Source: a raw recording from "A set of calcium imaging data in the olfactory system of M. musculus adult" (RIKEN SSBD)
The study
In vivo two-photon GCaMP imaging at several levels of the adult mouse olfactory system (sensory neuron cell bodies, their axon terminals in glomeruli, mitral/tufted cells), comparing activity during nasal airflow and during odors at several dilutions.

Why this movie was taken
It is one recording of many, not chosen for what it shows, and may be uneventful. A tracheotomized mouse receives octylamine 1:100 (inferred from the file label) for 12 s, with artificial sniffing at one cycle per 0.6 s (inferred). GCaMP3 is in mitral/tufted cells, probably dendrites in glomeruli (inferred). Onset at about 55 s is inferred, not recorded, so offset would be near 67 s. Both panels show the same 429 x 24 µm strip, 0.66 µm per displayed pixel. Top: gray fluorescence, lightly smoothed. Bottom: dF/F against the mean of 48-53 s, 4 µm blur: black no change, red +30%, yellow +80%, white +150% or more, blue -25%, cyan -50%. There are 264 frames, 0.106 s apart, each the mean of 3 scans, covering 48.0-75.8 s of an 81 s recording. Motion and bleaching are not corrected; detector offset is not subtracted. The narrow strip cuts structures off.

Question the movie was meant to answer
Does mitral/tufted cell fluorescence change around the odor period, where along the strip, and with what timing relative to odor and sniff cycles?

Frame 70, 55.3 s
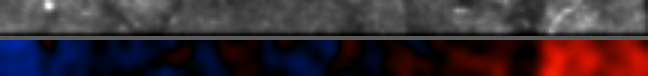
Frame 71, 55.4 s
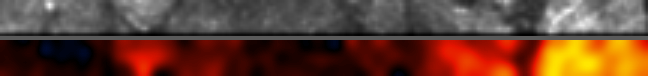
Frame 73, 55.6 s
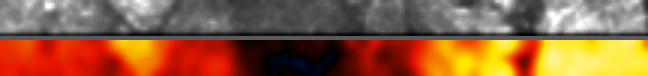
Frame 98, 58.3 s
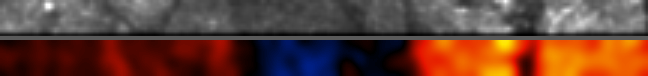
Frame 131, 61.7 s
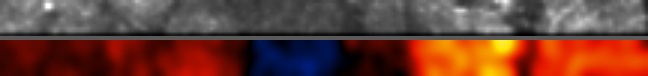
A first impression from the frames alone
One territory gives a brief first-sniff response, goes quiet for the rest of the odor, then ramps up seconds after it. Seen: the territory rises modestly at 55.4-55.6 s, is close to baseline in frames from 57.5 to 68 s apart from small pulses, is raised at 69.4 s, then climbs as a narrow strand from about 71 s to its highest level at 75.8 s. The notes covered the late rise but did not link it to the onset transient. The gray frames also show the territory brighter at 74-75.8 s. The notes say the rise repeats in three other octylamine trials. Inference: early excitation may be quenched by inhibition, and its slow release, slow recruitment by the persistently active neighbor or late odor arrival could then drive the tufts. The ramp has not clearly ended when the movie stops.

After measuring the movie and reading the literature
Neural patch brightens slowly around odor's end
In four of four repeats of one odor in one mouse bulb field, a small bordered patch stayed nearly silent for most of a 12 s odor and then brightened over several seconds from about when the odor ended; a weak flicker at the first sniff had the same fine pattern in three of the four.

The tests that would assign a cause could not be run: there were no odor-free trials, other durations, other dilutions or structural channel. The claim is limited to one territory, one field and four octylamine trials.

The strip crosses dendritic territories of mitral/tufted cells, the bulb's output neurons. One, at 238-265 um between dark borders, is almost silent during most of the odor (+2 to +6%) and then brightens to +50-60%, in 4 of 4 trials. Fits to unsmoothed traces put the start at 66.7-67.8 s. The interval includes the collapse of the odor-locked right patch in 3 of 4; in trial 11 it comes 1.1 s earlier. Half height comes at 70.7-71.2 s. So the climb is slow but starts around offset, not seconds after it. Two trials are still rising at the end and two have flattened or peaked.

Could processing have made it? Blur and three-scan averaging act over micrometers and 0.1 s, too small for a 50% change over several seconds. Single-plane excerpting could hide a depth shift, but registration leaves the rise unchanged in 4 of 4 and a reference spot is steady in 3 of 4; trial 11 is less secure. Leaked light does not fit a peak near 245 um with a dip before the bright neighbor. The clip ends at 75.8 s, so the end of the response is unseen.

The first-sniff transient is weaker. For it: strand contrast beats every pre-odor and later-odor window in 4 of 4, one only marginally, and its pixel map resembles the late-rise map above null in 3 of 4. Against it: the dark gap shows an equal or larger fractional change in 3 of 4, unregistered contrast was ambiguous in two trials, and subtracting the neighbor's pulses leaves nothing. I read it as a small real component on diffuse signal.

Cause is untested. The neighbor alone is not sufficient, being bright through the odor while this territory was silent, although the two rise together later. Release of inhibition and recovery of over-stimulated input as a clinging amine washes out are about equally likely; no suppression below baseline was seen, which weakens the first. Late arrival or a fixed delay from onset remains possible because every exposure lasts 12 s.

The nearest paper opened, PMC13066794, already reports offset activity in mouse mitral/tufted glomeruli lasting seconds. What is left is the sequence within one territory. The probable source could not be read. I judge this a repeatable new example of a known kind.

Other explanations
Slow recruitment by the bright neighbor (about 8%). For: after 68.5 s the two rise together, r = 0.90-0.96. Against: the neighbor was bright through most of the odor while the territory was silent (ratio 0.02-0.07 in odor, 0.40-0.67 late), so instantaneous drive is not sufficient. Slow build-up is not excluded.

Late odor arrival or a fixed delay from onset (about 8%). For: every exposure is 12 s, so delay from onset is inseparable from offset; trial 11's early start fits it as well. Against: the start lies near offset-linked changes elsewhere in the strip.

Scattered light. Excluded as the main source of the late rise by the local peak and the groove dip. It contributes to the first-sniff transient: the dark gap changes as much in dF/F in 3 of 4 trials. It does not readily explain a first-sniff map matching the late map in 3 of 4.

Motion, focus, or a new dendrite entering the plane (about 5%). For: territory image correlation with baseline falls to 0.77-0.88; no structural marker; trial 11 spot unsteady. Against: lateral registration leaves the rise almost unchanged in 4 of 4; uneven activation would also lower the correlation.

Bleaching or blood-volume change (about 1%): unlikely from sign, size (+50-60%) and opposite or flat neighbors.

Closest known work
Nearest: PMC13066794 (opened). Two-photon imaging of mitral/tufted dendrites in mouse glomeruli: distinct populations respond to onset and offset, the two patterns are anticorrelated and persist for seconds, and release of inhibition is proposed. Same: cell type and level, offset timing, activation of glomeruli quiet in odor. Differs: awake, GCaMP6f, 5 s odors, population analysis. Left as possibly new: one territory showing a weak first-sniff signal, silence, then a slow ramp; not found in the passages read.

PMC3578271 (opened): OFF responses in juxtaglomerular neurons, with longer odor giving later OFF response. Same: offset excitation in the glomerular layer, and the control missing here. Differs: interneurons, short pulses.

PMC8059884 (opened): glutamate onto mitral/tufted dendrites shows onset-transient, facilitating and suppressive patterns. Same: separate motifs. Differs: no post-odor ramp in the passages read.

PMC11908152 (opened): mitral/tufted glomeruli that respond less at higher concentration; compatible with reading (a). It cites Lecoq 2009 on peripheral adaptation at high concentration (PMC6666444), which could not be opened.

PMC6768483 (opened): slow and fast receptor responses by bulb region; relevant to late arrival only.

PMC6597857 (opened): artificial inhalation in tracheotomized mice; similar method, not this result in the passages read.

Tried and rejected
Scattered light as the main source of the late rise: rejected by spatial profiles. Lateral drift as its source: rejected, since registration changes the late value by about 0.01. Suppression below baseline in this territory: not found. Neighbor-subtracted first-sniff response: residual about zero in 4 of 4, inconclusive. Strict offset start in all trials: narrowed, 3 of 4 intervals include the apparent offset. A rhythm during the ramp: spectral peaks vary from 1.03 to 1.64 Hz, no claim. A never-ending ramp: 2 of 4 flatten or peak.

